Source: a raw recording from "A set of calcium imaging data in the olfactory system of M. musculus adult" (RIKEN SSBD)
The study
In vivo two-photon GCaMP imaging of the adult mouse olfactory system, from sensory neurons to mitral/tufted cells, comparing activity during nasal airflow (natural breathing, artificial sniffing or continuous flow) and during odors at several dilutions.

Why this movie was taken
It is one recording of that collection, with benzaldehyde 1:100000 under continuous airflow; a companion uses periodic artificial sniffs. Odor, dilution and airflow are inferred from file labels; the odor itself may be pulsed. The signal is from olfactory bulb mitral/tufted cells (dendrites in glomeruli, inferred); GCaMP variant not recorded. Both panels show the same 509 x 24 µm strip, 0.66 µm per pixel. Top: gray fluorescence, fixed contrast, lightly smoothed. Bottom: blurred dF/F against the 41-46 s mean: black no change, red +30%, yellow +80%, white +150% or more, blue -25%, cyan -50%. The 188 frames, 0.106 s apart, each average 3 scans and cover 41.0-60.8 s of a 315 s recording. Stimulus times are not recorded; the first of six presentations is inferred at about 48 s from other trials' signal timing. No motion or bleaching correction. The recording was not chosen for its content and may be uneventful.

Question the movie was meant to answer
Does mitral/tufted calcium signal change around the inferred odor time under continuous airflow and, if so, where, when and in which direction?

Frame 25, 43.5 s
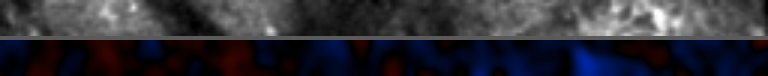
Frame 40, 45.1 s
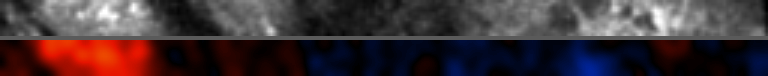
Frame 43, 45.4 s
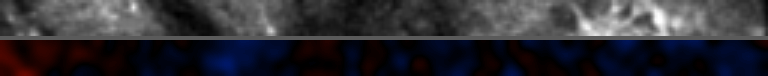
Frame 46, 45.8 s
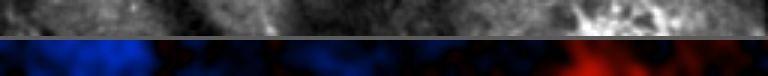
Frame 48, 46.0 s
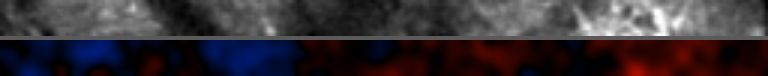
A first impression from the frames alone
Two adjacent glomeruli often fluctuate in opposite directions at rest, yet rise together when driven strongly. Seen: the first patch is up while the neighbour is down at 43.2, 46.1, 47.8, 48.9, 55.1, 56.8 and 59.6 s. The reverse appears at 44.9, 47.1, 48.3, 53.9 and 59.2 s. Each change fills much of its patch and is usually about 5-13%. Exceptions exist: both are low at 43.8, 44.4, 48.8 and 57.9 s, and both are high at 46.6 s. Both also join the volleys at 49.2-50.0 s. The notes judged such pairings one at a time and dismissed lateral inhibition, but the repeated opposition with either patch on top is not explained. Known from other work: short-axon and granule cells can carry inhibition between glomeruli. Inference: the two may compete weakly at rest, with shared sensory drive overriding this. A tilt or focus shift, or selection of contact-sheet frames, could also produce the pattern.

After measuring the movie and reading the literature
Two neighbouring glomeruli: opposition at rest not established
Two neighbouring patches of smell-processing neurons sometimes move in opposite directions, but over all the quiet frames this is not clearly more than chance; it is suggestive only in the ten seconds after the odor response, and did not repeat in the one companion recording.

The decisive tests could not be run: correlation over the full 315 s with its six presentations, a second continuous-airflow recording, or any manipulation of inhibition. The mechanism is therefore untested, and all counts concern one pair of glomeruli in one excerpt.

In the olfactory bulb each glomerulus pools one receptor's input onto mitral and tufted dendrites. The first reader saw two neighbours, A and B, moving oppositely at rest yet rising together with odor, and suggested weak competition overridden by shared drive.

The frames are mostly read correctly: 10 of the 12 listed are clearly opposite, by 4-18%. The fluctuations are real, with half-patch correlations of 0.96 and 0.91.

The general claim is not established. Over 169 rest frames r is -0.12 (p 0.34). A and B are opposed in 99 of 169 frames (p 0.07), or 41 of 70 when both exceed 5% (p 0.33). Before the odor, where 7 of the 12 listed frames lie, r is +0.15. This null excludes strong but not weak opposition: power is 0.95 for a true r of -0.4 and only 0.39 for -0.2. Subtracting the strip mean gives -0.35, but stronger negatives with distant patches, so it is a by-product.

The main evidence against my reading is the post-odor stretch. There r is -0.45 (single-pair p 0.0005), A and B are opposed in 59 of 94 frames, and r falls from -0.25 to -0.59 across its thirds. It survives other detrending, the second panel, binning and global motion regression. However, the epoch was chosen after looking, the family-wise p is 0.054 to 0.10, and motion estimates from B's own region reduce it to -0.21, though these absorb calcium signal too. It repeated in 0 of 1 companion movies: under periodic airflow A and B move together (0.63, 0.80) and the post-odor residual is 0.00 against a chance limit of 0.22. Airflow differs, so that test is partial.

I favour mostly independent basal activity with power near 1.2 Hz plus a common odor response (65%), with a transient post-odor antiphase state as the main rival (25%). Inhibition and differing phase preference cannot be told apart here.

The record holds no paper text, and the probable source, Iwata et al. 2017, could not be opened. The nearest paper opened, PMC7378796, shows sniff-phase diversity; PMC4801895 shows evoked lateral inhibition. Left as new is only the unreplicated post-odor antiphase, which the remaining five presentations would settle.

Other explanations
1) Post-odor antiphase, by reciprocal inhibition or by different phases of a shared slow rhythm: about 25%. For: r -0.45; cross-spectral phase 146-154 degrees at 1.0-1.3 Hz, coherence about 0.6 from few segments; -0.53 and -0.54 with 2- and 3-frame binning. Against: epoch chosen after looking, family-wise p 0.054-0.10, 0 of 1 repeats. Inhibition and phase preference cannot be separated. 
2) Steady competition at rest, the first reader's inference: about 4%. Against: pre-odor r +0.15. 
3) Motion, tilt or focus: about 4%. Against: shifts estimated from the bright right-hand structure (estimator recovers injected 0.5-1 px shifts) explain 2-5% of A and B, leaving -0.44. For: regressing estimates made from the patches themselves weakens it to -0.38 (A region) and -0.21 (B region); those estimates absorb calcium signal too (R2 up to 0.50), so local tilt is not excluded. 
4) Detector droop or crosstalk: about 2%. Against: the dark gap tracks A weakly and positively (0.06, 0.23). 
5) Analysis artefact: removing the strip-wide mean makes A-B -0.35 (p 0.0015), but also A-D -0.53 and A-F -0.68, so it cannot count as support.

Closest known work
Nearest opened: PMC7378796 (passages): OSN glomeruli and M/T cells lock to sniffs with differing phase preferences, two-photon GCaMP6f. Same kind of signal; sniff-referenced, no pairwise resting opposition in the passages. 
PMC4801895 (opened, passages): driving M/T cells of neighbouring glomeruli hyperpolarizes a recorded M/T cell; evoked, not ongoing. 
PMC13116878 (opened, passages): ongoing glomerular calcium fluctuations and glomerulus-specific basal activity; no opposition in the passages. 
PMC3610170 (opened, passages): glomerular time courses share whole-bulb sniff-linked fluctuations, the opposite sign. 
PMC6565375, PMC11908152 (abstracts only): candidate interglomerular circuits or models. 
Left as new: only an unreplicated 10 s post-odor antiphase in one pair.

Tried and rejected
Could not be run: full 315 s cross-correlation, a second continuous-airflow trial, calcium-insensitive channel, GABA or short-axon cell manipulation, breathing trace. Run: rest-wide and epoch correlations, lags, shuffles, opposed-frame counts against shuffles, power simulation, ROI sweep, detrendings, decoded lower panel, global and local motion regression, motion injection control, temporal binning, other pairs, bands, periodic residual sensitivity. At A peaks B is below zero in 4 of 7, at A troughs in 5 of 13; at B peaks A is below zero in 9 of 16, at B troughs in 4 of 16. Band-limited r pre/post: 0.33/-0.49 (0.3-1 Hz), -0.23/-0.55 (1-2 Hz), -0.02/-0.20 (2-4 Hz). A check failed on syntax. Rendering: gray panel and decoded dF/F panel agree, so gamma and color scaling did not create it; the 4 um blur is smaller than the patches and adds positive, not negative, coupling; 3-scan averaging cannot be undone, but further binning does not remove the post-odor value. Excerpting one presentation, and reading selected contact-sheet frames (10 of 19 strong frames opposed), could produce the impression of a rule.

